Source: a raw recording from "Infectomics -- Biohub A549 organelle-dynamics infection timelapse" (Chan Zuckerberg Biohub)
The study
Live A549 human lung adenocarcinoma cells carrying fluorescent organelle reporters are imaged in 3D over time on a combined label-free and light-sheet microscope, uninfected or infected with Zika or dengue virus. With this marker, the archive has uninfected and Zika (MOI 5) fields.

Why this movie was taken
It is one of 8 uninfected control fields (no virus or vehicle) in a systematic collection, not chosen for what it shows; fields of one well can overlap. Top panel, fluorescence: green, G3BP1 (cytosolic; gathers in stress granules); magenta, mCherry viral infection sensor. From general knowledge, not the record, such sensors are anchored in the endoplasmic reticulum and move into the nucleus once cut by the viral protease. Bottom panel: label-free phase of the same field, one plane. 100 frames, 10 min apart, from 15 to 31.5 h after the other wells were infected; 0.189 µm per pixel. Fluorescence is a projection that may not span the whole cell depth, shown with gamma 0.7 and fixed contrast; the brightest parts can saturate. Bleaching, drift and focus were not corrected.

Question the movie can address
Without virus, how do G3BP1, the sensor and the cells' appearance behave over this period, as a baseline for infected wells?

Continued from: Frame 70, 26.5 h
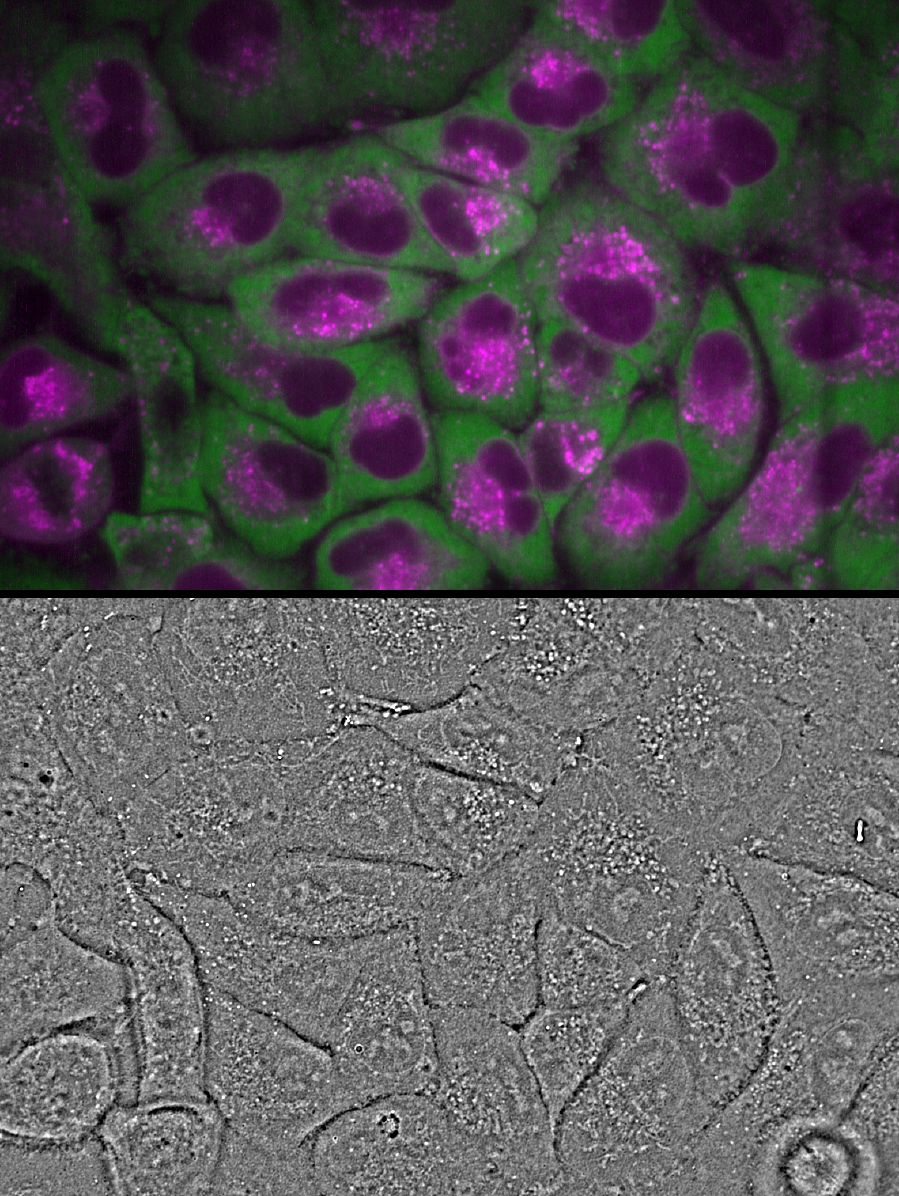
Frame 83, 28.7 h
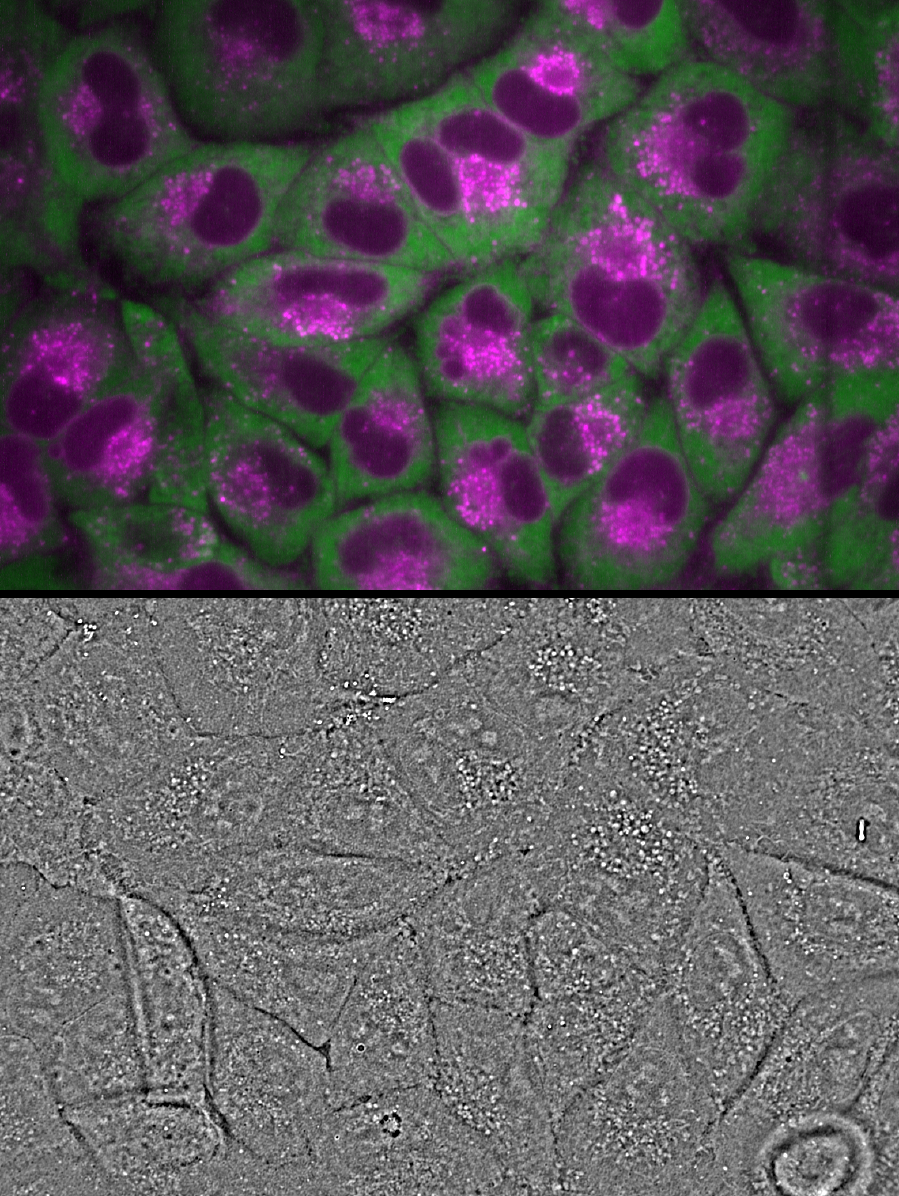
The sister pair born at 25.8 h probably becomes one binucleate cell. The border between them is still sharp in phase at 26.8 h, is gone by 27.2 h and does not return. By 28.7 h two separate nuclei lie in continuous G3BP1-filled cytoplasm and share one cluster of sensor puncta, with matching granules in phase. The puncta already faced each other across the young border, so late regression of the furrow before abscission is more likely than fusion of separate cells, though overlap is not fully excluded. This shows how the sheet's binucleate cells can arise without virus.

The large lower-left cell finishes dividing: it is furrowing at 26.7 h, has become two rounded bodies by 26.8 h, and these have largely flattened by 27.2 h. The visible daughter's nucleus then enlarges while its puncta collect on one flank. Its upper neighbour, probably newborn at about 26.2 h, keeps spreading as its nucleus enlarges and its puncta loosen from a tight cluster into a broad cloud, as expected in early G1.

The lower-right round cell still does not divide. G3BP1 forms no convincing stress granules, and nuclear sensor stays faint.

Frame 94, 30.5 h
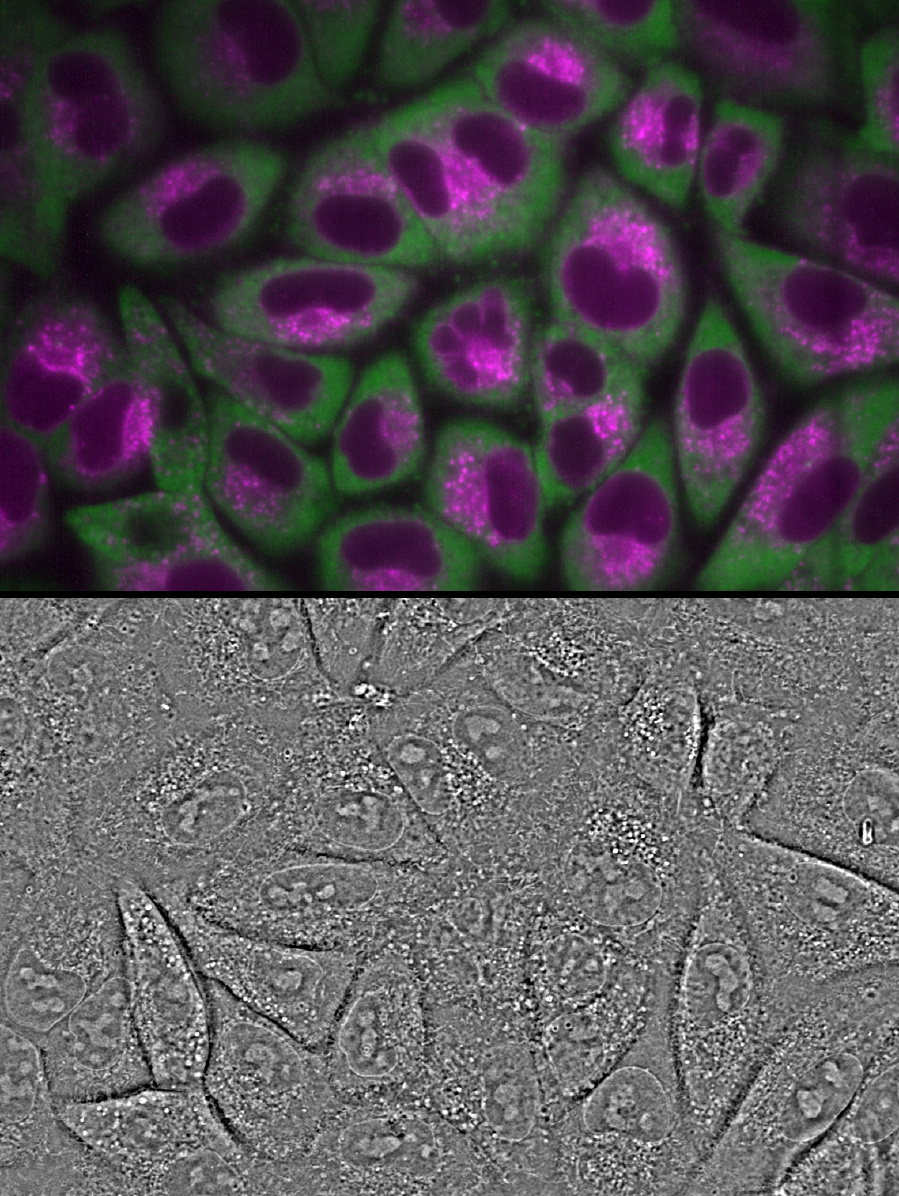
Two more cells divide. The top cell is round at 29.0 h, split and blebbing by 29.3 h, and its daughters are flattening by 29.7 h. In the upper-right cell, the bilobed nucleus is intact at 29.3 h; the cell is round by 29.7 h, furrowing with many blebs at 30.2 h, and by 30.5 h has two daughters whose nuclei exclude G3BP1. While the mother was round its sensor puncta lay mostly to one side, and one daughter now carries visibly more, so vesicle inheritance can be unequal.

The probable binucleate cell keeps two nuclei around one shared vesicle cluster, strengthening that reading. Nuclear shape runs both ways: the central cell's nucleus keeps several petal-like lobes, while its lower neighbour's smooths into an oval.

The lower-right round cell slides out of view undivided, revealing spread cells with intact nuclei beneath it; it was probably detached above the sheet. The darker cell borders at 30.5 h mainly reflect focus. G3BP1 stays granule-free and nuclear sensor faint.

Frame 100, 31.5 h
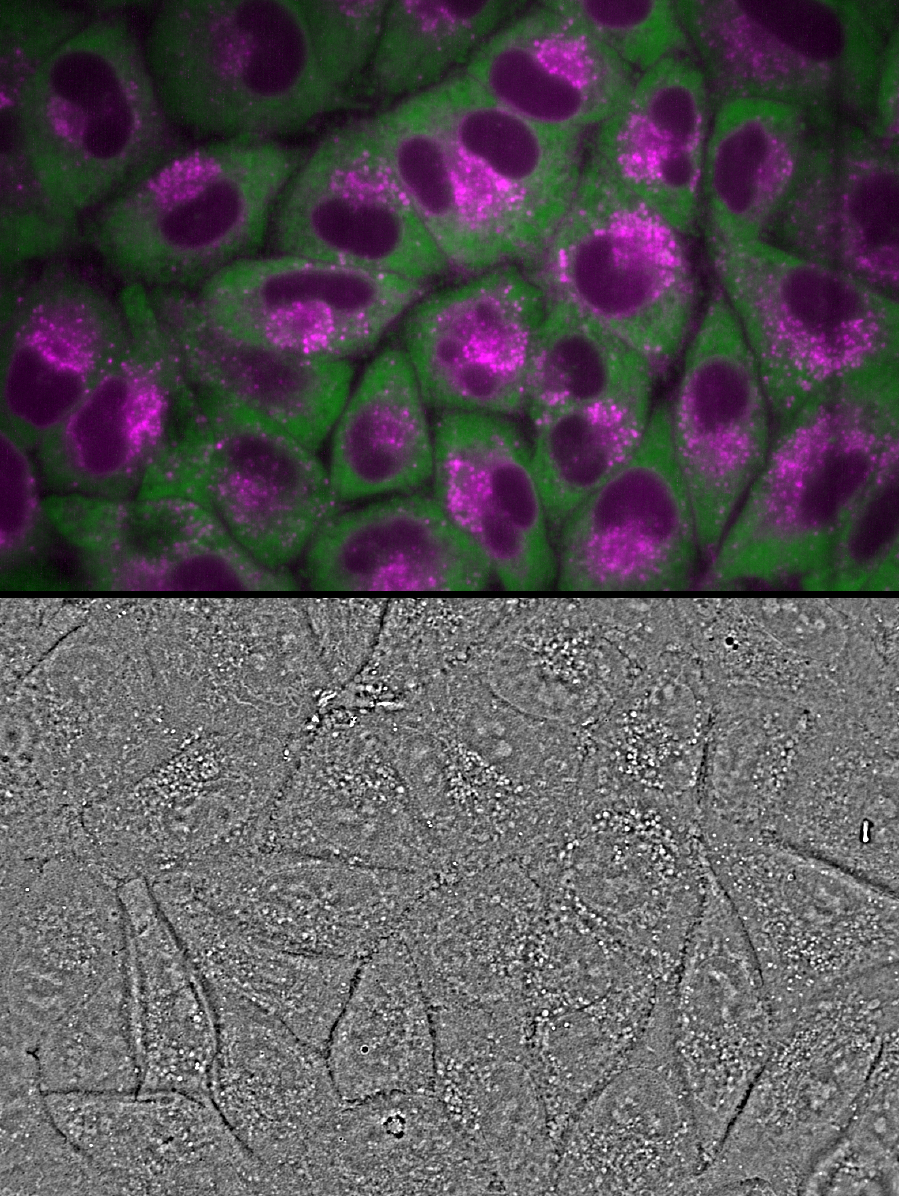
The last newborn pair returns to interphase, and no other cell visibly enters mitosis in this hour. In the upper-right daughters, the nuclei enlarge and the dark cleft between the cells fades in phase, probably as they flatten and re-form contacts. The left daughter's nucleus has a large and a small lobe by 31.5 h, and that cell still holds more sensor puncta than its sister, supporting unequal vesicle inheritance.

Below the petal-lobed cell, the oval nucleus indents beside its puncta from about 30.8 h and is bilobed by 31.3 h, so smoothing can reverse within an hour. The probable binucleate cell still shares one vesicle cluster. When focus shifts, probably toward the cell base, G3BP1-filled cytoplasm nearly closes the gaps between cells, so those gaps were not loss of the sheet.

Over 16.5 h, then, division, binucleation and nuclear reshaping occur without virus, without convincing stress granules and without sustained nuclear sensor gain. Infected wells must be judged against that background.

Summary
These uninfected A549 cells keep a living sheet going by continual division. G3BP1 stays dispersed in the cytosol, as expected when little untranslated mRNA is available to nucleate stress granules; several cells also hold one small, lasting G3BP1 focus at the centre of their vesicle cloud. The sensor marks perinuclear puncta, probably lysosome- or Golgi-related, plus faint nuclear signal. About fifteen cells divide between 15.2 and 30.2 h, four of them around 22.7–23.3 h and one probably at the field's left edge at about 26.0 h. In each well-resolved case the nuclear boundary breaks down, the cell rounds up within retraction fibres (22.5 h), and daughters form roughly 30–40 minutes after breakdown. They then exclude G3BP1 from new nuclei, regather puncta beside them and spread. A giant cell divides more slowly at about 16.3 h, probably three ways, and its smallest daughter seems to merge with a sister by 18.3 h. Sisters born at 25.8 h lose their border by about 27.2 h and probably become one binucleate cell. Between divisions, nuclei turn and change lobing within tens of minutes. One round cell at the lower right never divides and was probably detached. The sheet is still intact at 31.5 h.

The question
The movie answers this clearly in qualitative terms for one field, but only partly as a general baseline. G3BP1 remains diffuse, without convincing stress granules, even during mitosis (16.7, 22.5, 25.7 and 31.5 h). The sensor shows no sustained nuclear gain: in typical nuclei it stays at about 0.6–0.8 of the signal just outside, with no upward trend. Its faint nuclear signal, bright puncta and mixing through the cell at mitosis could still be misread as infection, and a single focus could be misread as a stress granule. In phase, rounding, blebbing, gaps and refractile granules all occur without virus. The 15.0 h fluorescence is too blurred to exclude small granules, and focus shifts mimic G3BP1 loss at 24.3 h. A Zika-infected field from another well of the set shows that both reporters can respond: many nuclei become brighter in sensor than their surroundings, up to about threefold, and several cells carry multiple scattered G3BP1 foci. One field each cannot set sensitivity or rates.

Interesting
Sister cells born at 25.8 h appear to rejoin, with two nuclei sharing one vesicle cluster through 31.5 h. Late furrow regression could feed the sheet's multinucleate cells. I am fairly confident, though overlap is possible. Membrane and midbody markers, with DNA, would test it.

Interphase nuclei gain and lose lobes and turn together with their puncta, and one goes from bilobed to oval to bilobed again. Cytoskeletal forces acting on a soft envelope could do this. Shape change is clear, its cause is not. Lamin and centrosome imaging during nocodazole or dynein inhibition would separate pulling from rotation.

One cell keeps a single G3BP1 focus amid its vesicles from about 22.8 h to beyond 31 h, and at least two others hold similar foci for hours. One per cell at the vesicle hub suggests the centrosome, but this is a guess; a centrosome marker would test it.

Refractile granules become more numerous, by about 60% between 15.2 and 31.5 h. They also rise by about 40% in another field of this well and in a control well whose cells appear to lack the sensor, so sensor build-up is not needed to explain them. Culture age, crowding or light are likelier, and focus may add to the trend. LAMP1 and lipid-droplet staining, and fields spared illumination, would distinguish these.

